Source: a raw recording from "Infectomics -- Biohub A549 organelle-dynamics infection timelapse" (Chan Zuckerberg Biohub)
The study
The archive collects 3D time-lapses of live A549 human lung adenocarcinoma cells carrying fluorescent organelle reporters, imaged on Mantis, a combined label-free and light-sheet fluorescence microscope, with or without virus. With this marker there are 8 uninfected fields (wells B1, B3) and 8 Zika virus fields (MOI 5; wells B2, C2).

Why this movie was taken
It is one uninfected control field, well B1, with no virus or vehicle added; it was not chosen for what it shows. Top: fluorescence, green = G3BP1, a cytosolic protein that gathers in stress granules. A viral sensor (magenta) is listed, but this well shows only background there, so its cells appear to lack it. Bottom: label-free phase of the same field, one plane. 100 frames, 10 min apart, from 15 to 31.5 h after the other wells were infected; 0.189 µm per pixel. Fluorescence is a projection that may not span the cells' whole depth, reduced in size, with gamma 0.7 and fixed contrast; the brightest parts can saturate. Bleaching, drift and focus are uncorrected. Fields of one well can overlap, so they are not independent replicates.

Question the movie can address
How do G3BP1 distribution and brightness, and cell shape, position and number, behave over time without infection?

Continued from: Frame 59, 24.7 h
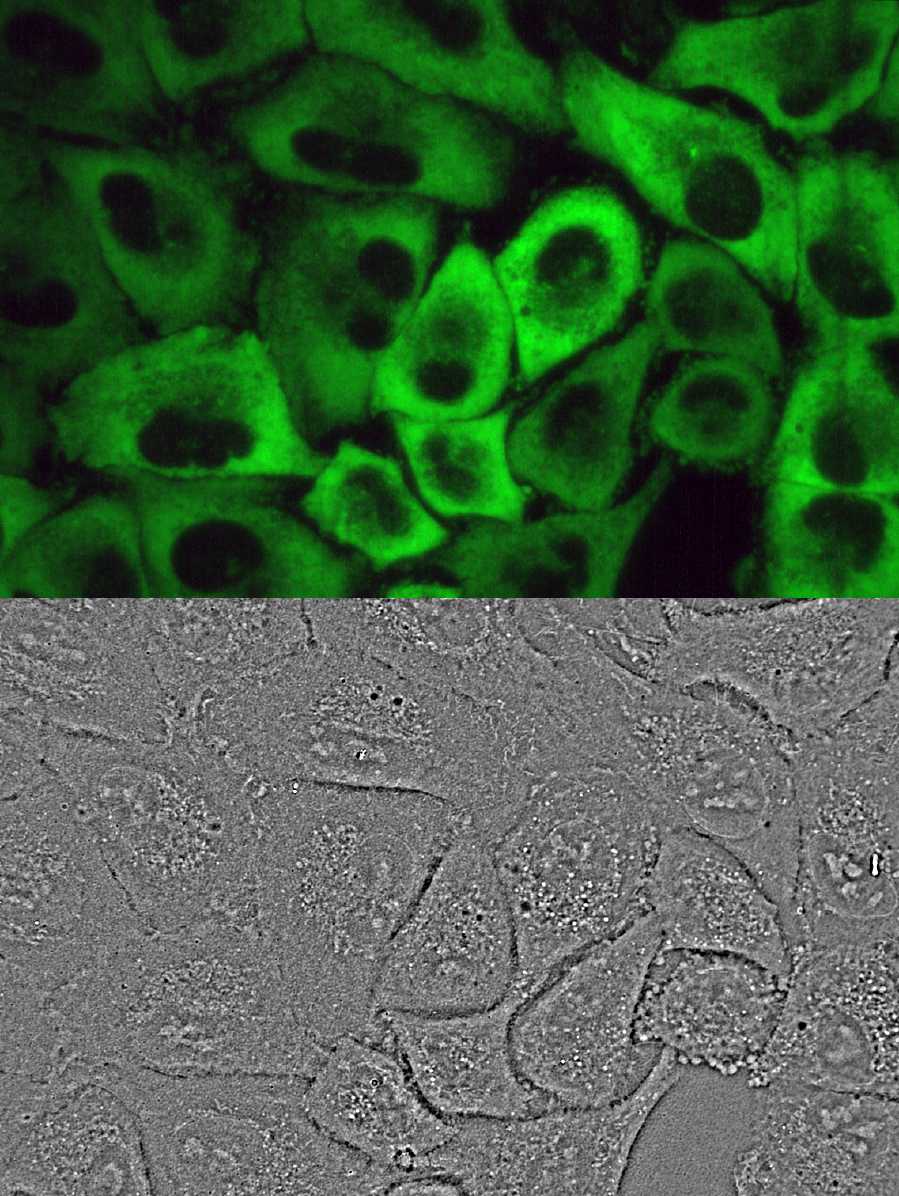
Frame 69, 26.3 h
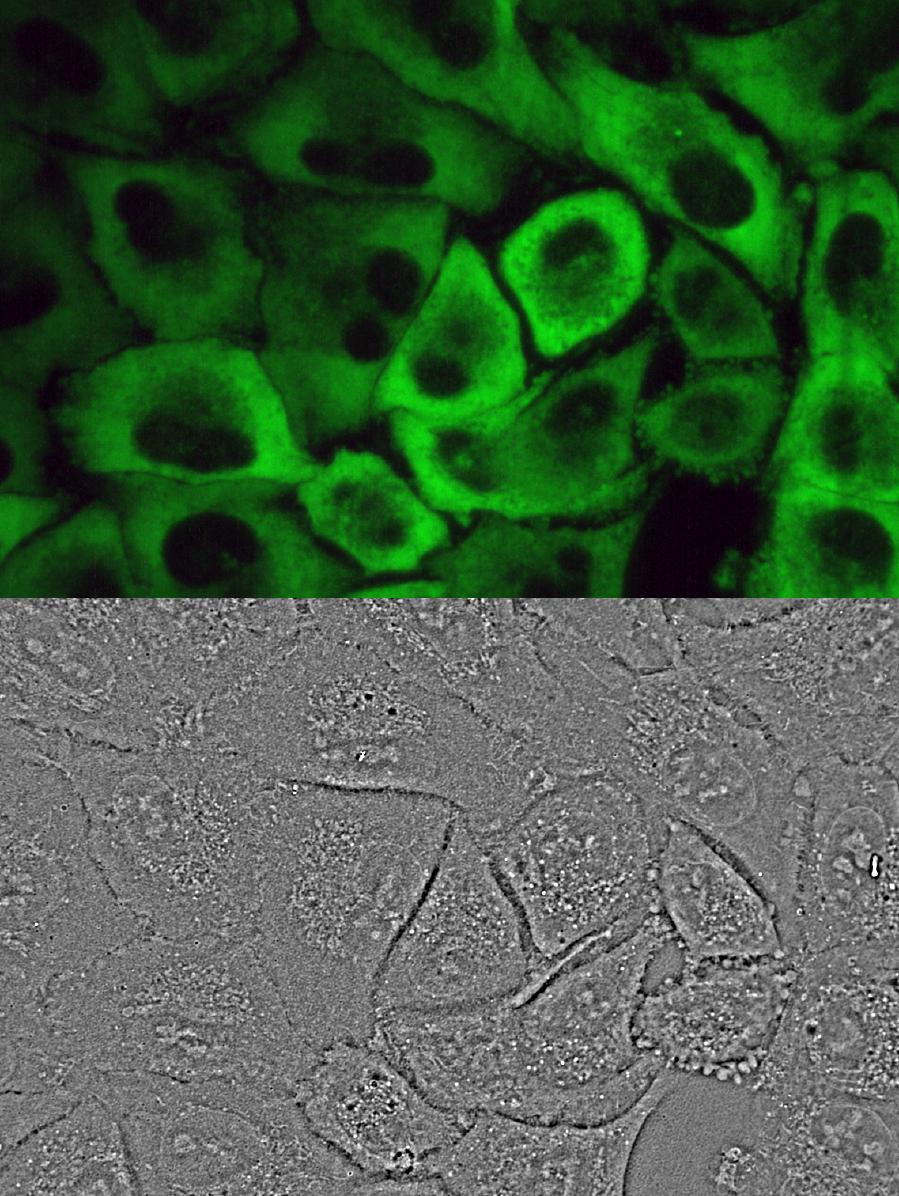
The right-hand daughter of the multipart cell is spreading across its dim neighbour. Its lower corner lengthens into an arm along that cell's base by 25.5 h, and by 25.8 h the boundary between them is hard to trace in phase and fluorescence. One cell has probably slid a thin lamella over or under the other. Fusion would also erase the boundary, but soluble G3BP1 should then even out within minutes, and the two sides still differ in brightness at 26.3 h.

The round neighbour's upper daughter reverses its earlier spreading: by 25.0 h it has shrunk into a bleb-fringed oval, then it turns angular and smooth by 26.3 h, meeting its sister along a straight border. Post-mitotic recovery is therefore not one-way here. The sister flattens but keeps its blebs over 3 h after cleavage.

The bright compact cell withdraws its pointed base after 26.0 h, opening clefts beside its neighbours. G3BP1 stays dispersed, and the older daughter's speck persists.

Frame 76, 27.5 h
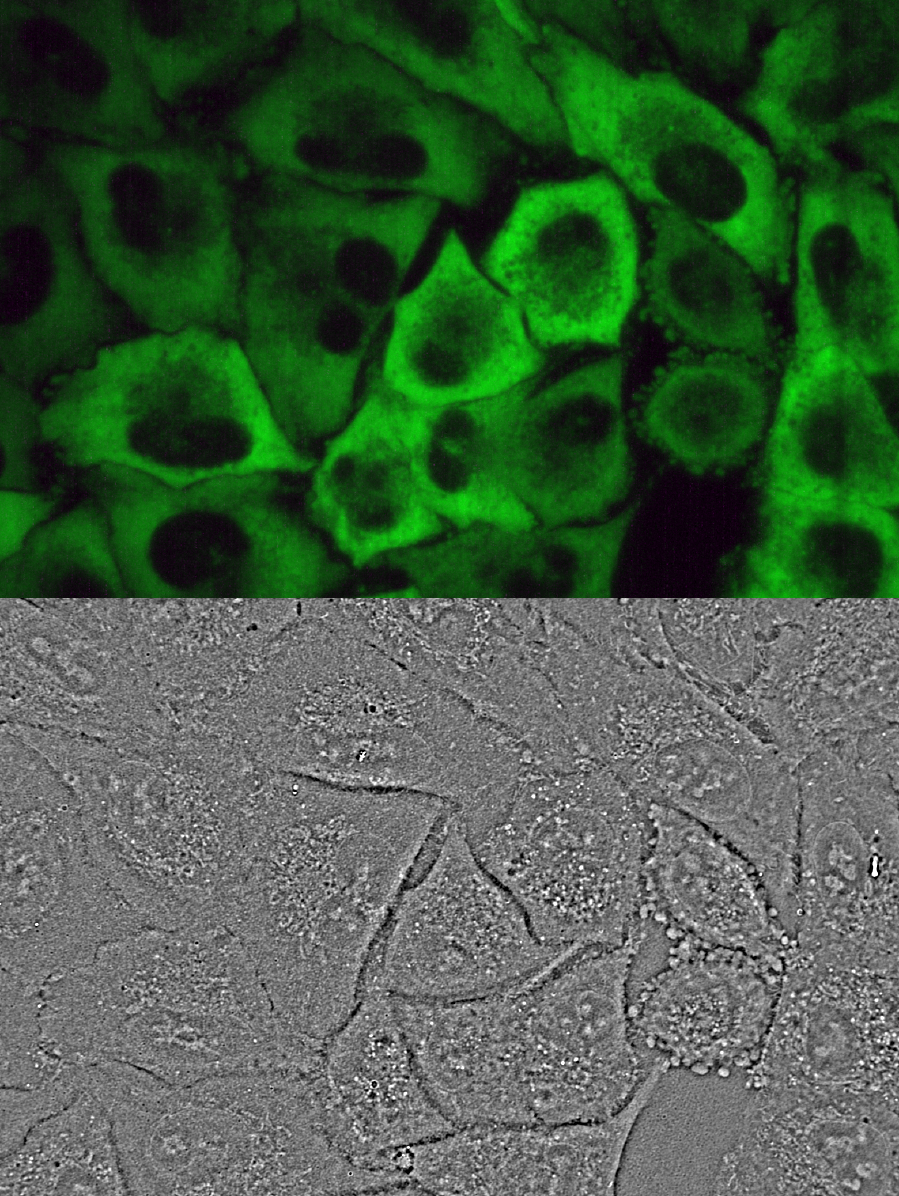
The right-hand daughter of the multipart cell withdraws the arm it had laid along its dim neighbour's base. The arm is intact at 26.7 h but shortened to a blunt lobe by 27.0 h, while the dim cell keeps its own G3BP1 level. That argues further against fusion; phase still shows one outer outline around both, so some overlap probably remains. Its sister extends upward to meet it by 27.0 h, and the teardrop cell draws in its lower tip, opening a slit along its left side by 27.5 h. Actomyosin contraction and protrusion are probably trading substrate here.

The round neighbour's upper daughter becomes bleb-fringed again, and by 27.5 h its lower sister is rounder and a beaded cleft replaces much of their border. Over 4 h after cleavage, persistent cortical contractility or weak adhesion seems more likely than delayed cytokinesis; both keep G3BP1-poor nuclei, without fragmentation.

The bright compact cell broadens its base and rejoins the teardrop cell. G3BP1 stays dispersed; a streak over the right-hand daughter's notched nucleus is probably folded cytoplasm.

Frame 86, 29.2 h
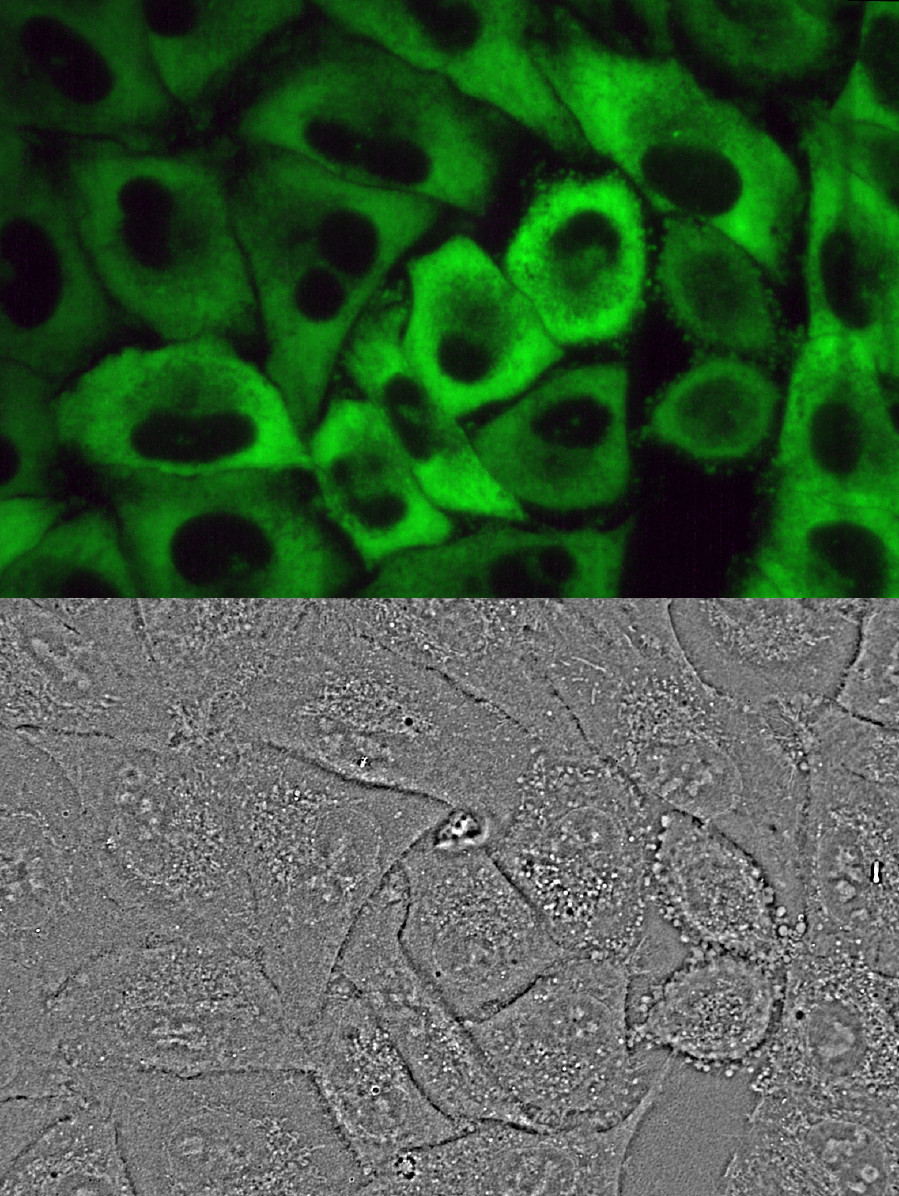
The right-hand daughter of the multipart cell changes direction and moves into the slit beside the teardrop cell. Small fringed projections enter from 28.0 h, but the main advance comes between 28.8 and 29.2 h, when a broad G3BP1-positive front fills much of the slit and the cell becomes a narrow spindle. Actin-driven protrusion into free substrate probably leads, with the cell body pulled after it. A distinct border now separates it from the dim cell in phase and fluorescence, confirming overlap rather than fusion. The streak over its nucleus is still visible at 29.2 h as the nucleus narrows, which fits a lasting nuclear fold better than a passing one. The dim cell's nuclear area also holds a small G3BP1 focus throughout.

Over the same interval the teardrop cell loses its pointed top and becomes blunt. A refractile body lacking G3BP1 is first seen at 28.2 h below the cell with the lobed nucleus, reaches the lower end of the slit by 28.5 h and lies at its upper corner by 29.2 h. It was already travelling before the daughter advanced, so it is probably loose debris or a cell fragment moving along the cell surfaces.

The bright compact cell draws in, leaving G3BP1-positive beads around its edge from 28.3 h. Its nucleus still excludes G3BP1, so mitotic entry is not shown. The round neighbour's daughters remain bleb-fringed over 6 h after cleavage, and no granule response develops.

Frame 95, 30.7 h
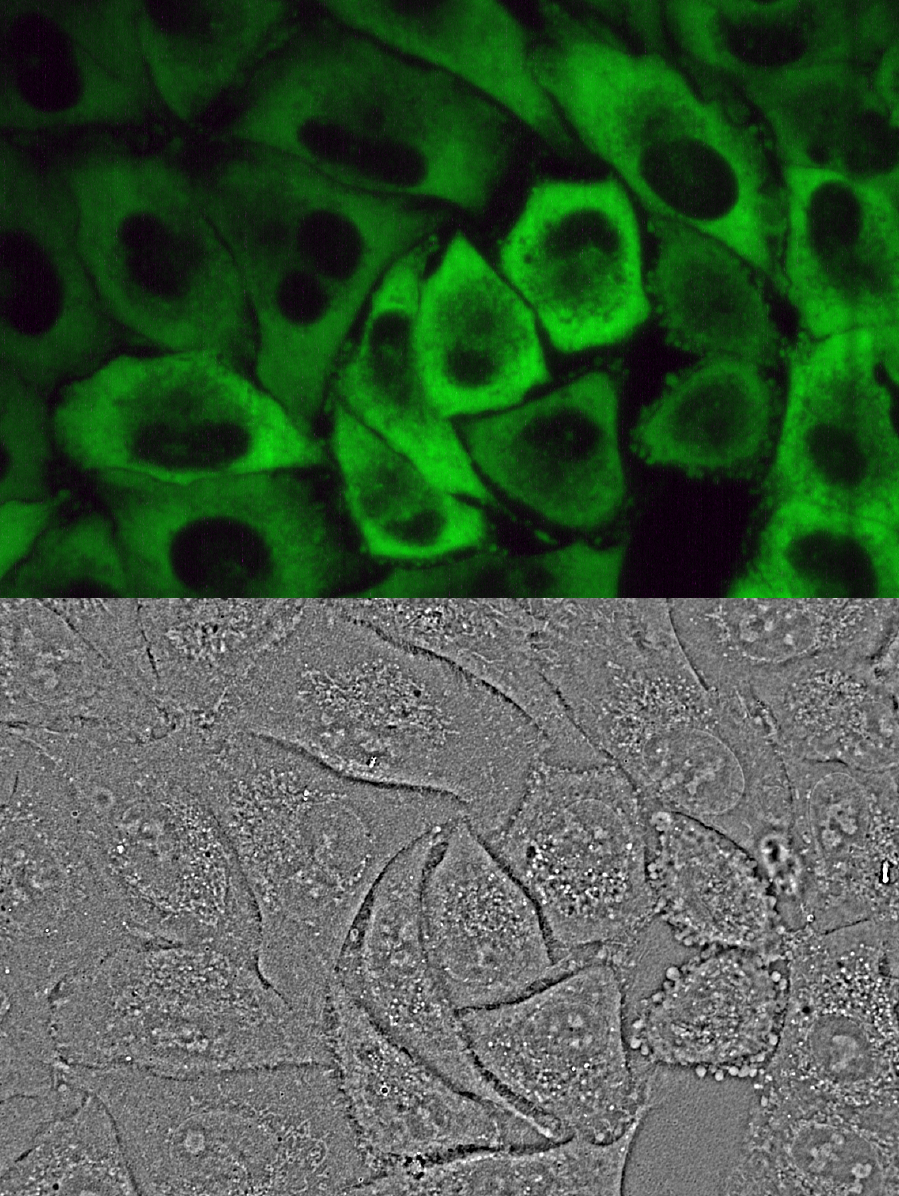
The bright compact cell re-spreads rather than dividing. It is still rounded and fringed with beads at 29.3 h, then flattens its top from 30.0 h and becomes a smooth-edged polygon by 30.7 h, with its indented nucleus excluding G3BP1 throughout. Its earlier contraction was therefore probably a motile cycle, with new adhesions now holding out its corners.

The teardrop cell stays blunt until about 30.0 h, then regains its point by 30.3 h while its lower right side pulls in, opening clefts toward the bright compact and dim cells. The spindle-shaped daughter beside it lengthens upward, and its sister spreads along its lower end, so the cells still trade substrate.

The refractile body moves onto the bright compact cell by 29.3 h and later crosses to the round neighbour's daughters. It passes over several cells without changing them visibly, which fits loose debris; its faint signal in the viral-sensor channel is probably autofluorescence.

Those daughters remain bleb-fringed nearly 8 h after cleavage, although the upper broadens slightly. No stress granules form.

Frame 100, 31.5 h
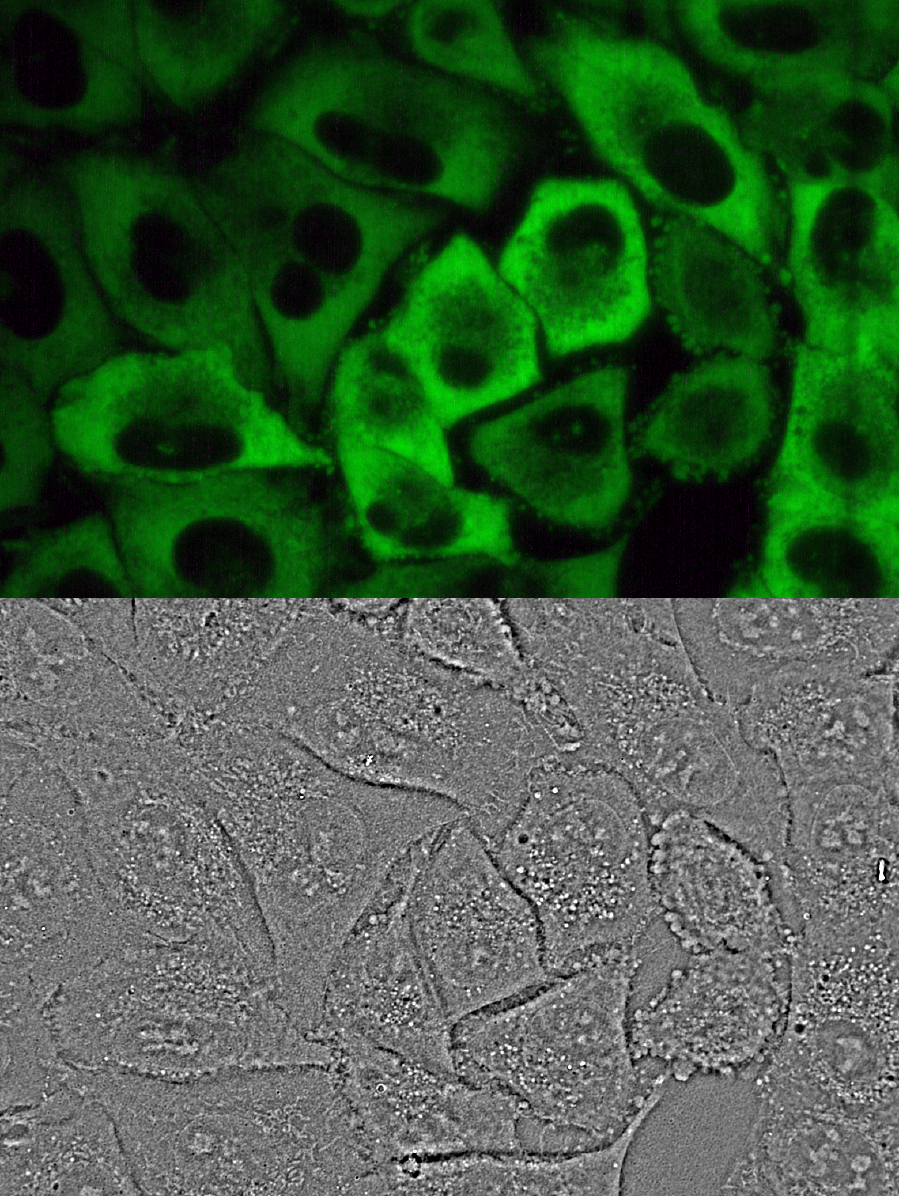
Another cell probably divides, at the top edge. Spread at 30.7 h, it pulls in its margins by 30.8 h, has a smooth rounded edge at 31.0 to 31.2 h, and blebs strongly by 31.3 h. By 31.5 h a small, angular cell is re-spreading there, with a G3BP1-poor nucleus and a beaded trail over the vacated substrate. This matches the earlier divisions, although the furrow and any sister lie out of view.

The spindle-shaped daughter of the multipart cell keeps its long lower tail until 31.2 h, then withdraws it within about 10 minutes, probably as rear adhesions yield to actomyosin contraction. Its upper end also shortens while the teardrop cell broadens toward it, and its sister reaches into the space left by the tail.

The dim cell's nuclear area holds a small G3BP1 focus, possibly folded cytoplasm. The round neighbour's daughters remain bleb-fringed. Over 16.5 h, this uninfected field shows repeated division and contact remodelling, with G3BP1 staying dispersed and no widespread granule response.

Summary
These A549 cells form a living sheet in which division, adhesion and contraction continually redraw boundaries, while G3BP1 stays dispersed in the cytoplasm. One cell rounded at 15.2 to 15.5 h, divided by 15.8 h and re-spread with a G3BP1-free nucleus by 16.2 h. Its upper daughter's nucleus then grew from about 130 to 180 µm² in outline between 17 and 20 h. The round neighbour divided between 22.8 and 23.0 h, a large upper-right cell near 23.4 h, and the cell with the multipart nucleus between 23.8 and 24.0 h. Partly visible cells at the edges probably divided near 15.5, 17.7 and 31.3 h. G3BP1 filled the nuclear area during rounding and was excluded again afterwards, as expected from nuclear envelope breakdown and rebuilding.

Between divisions, cells traded substrate. The two dim cells repeatedly detached and rejoined until about 22 h, with a pause near 20 h, probably as contraction alternated with actin-driven protrusion. Spreading cells largely closed the upper gap by 20 h, while the lower gap stayed open. At 31.5 h, the round neighbour's daughters were still blebbed.

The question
The movie answers partly. G3BP1 distribution is the clearest result: in frames sampled about every 70 minutes from 15.2 h, a count of compact bright spots found 3 to 11 per frame. The same count found 35 to 193 in a Zika-infected field, where many-granule cells are plain to see, and 0 to 22 in two other uninfected fields of this well. The reporter can therefore show granules under these imaging conditions, and cells here, including dividing ones, form only isolated specks. Blur at 15.0 h could hide granules. Shape and position change throughout, and divisions add cells, but traffic across the field edges prevents a growth rate. Mean G3BP1 signal fell by about a quarter between 20 and 31.5 h, yet bleaching, focus and cell traffic are uncorrected, so this is not evidence of less protein. One field per condition cannot say what Zika does to the average cell.

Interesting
1. Both daughters of the round neighbour are bleb-fringed over 8 h after cleavage, though the upper smoothed for a time, while other daughters largely smooth within about two hours. A shared origin suggests inherited contractility, weak adhesion or a mitotic error; in fly neuroblasts, trailing chromatids prolong cortical myosin activity and blebbing after anaphase, though only for minutes (PMC5569077). A daughter in another uninfected field of this well was also fringed for about 2 h and again later, so the state is not unique. The persistence is clear, the cause unknown. Myosin, chromosome and caspase reporters, ROCK inhibition and longer tracking would separate these.

2. The cell with three rounded G3BP1-poor compartments shows branched G3BP1-poor bars as a sphere at 23.7 h, then yields two daughters, each with one elongated nucleus at 24.3 h. The right-hand one looks two- or three-part at 24.5 to 24.7 h, and the other has several compartments from about 26.8 h. Mitosis may bring separate chromatin masses together without removing whatever makes nuclei lobe again. I am confident of two daughters, but not of the nuclear structure, because focus changes. Histone, lamin and centrosome labels in 3D would test it.

3. A single G3BP1 speck beside the nucleus of the first division's upper daughter is seen at 16.7 h and recurs from about 20 h to nearly 30 h. The cell beside it, probably its sister, also carries one from 18.8 h. One lasting speck in each fits a centrosomal region better than stress granules, but a reporter aggregate remains possible; confidence is low. Centrosome and poly(A) RNA labels, photobleaching, and cycloheximide with an arsenite control would distinguish them.

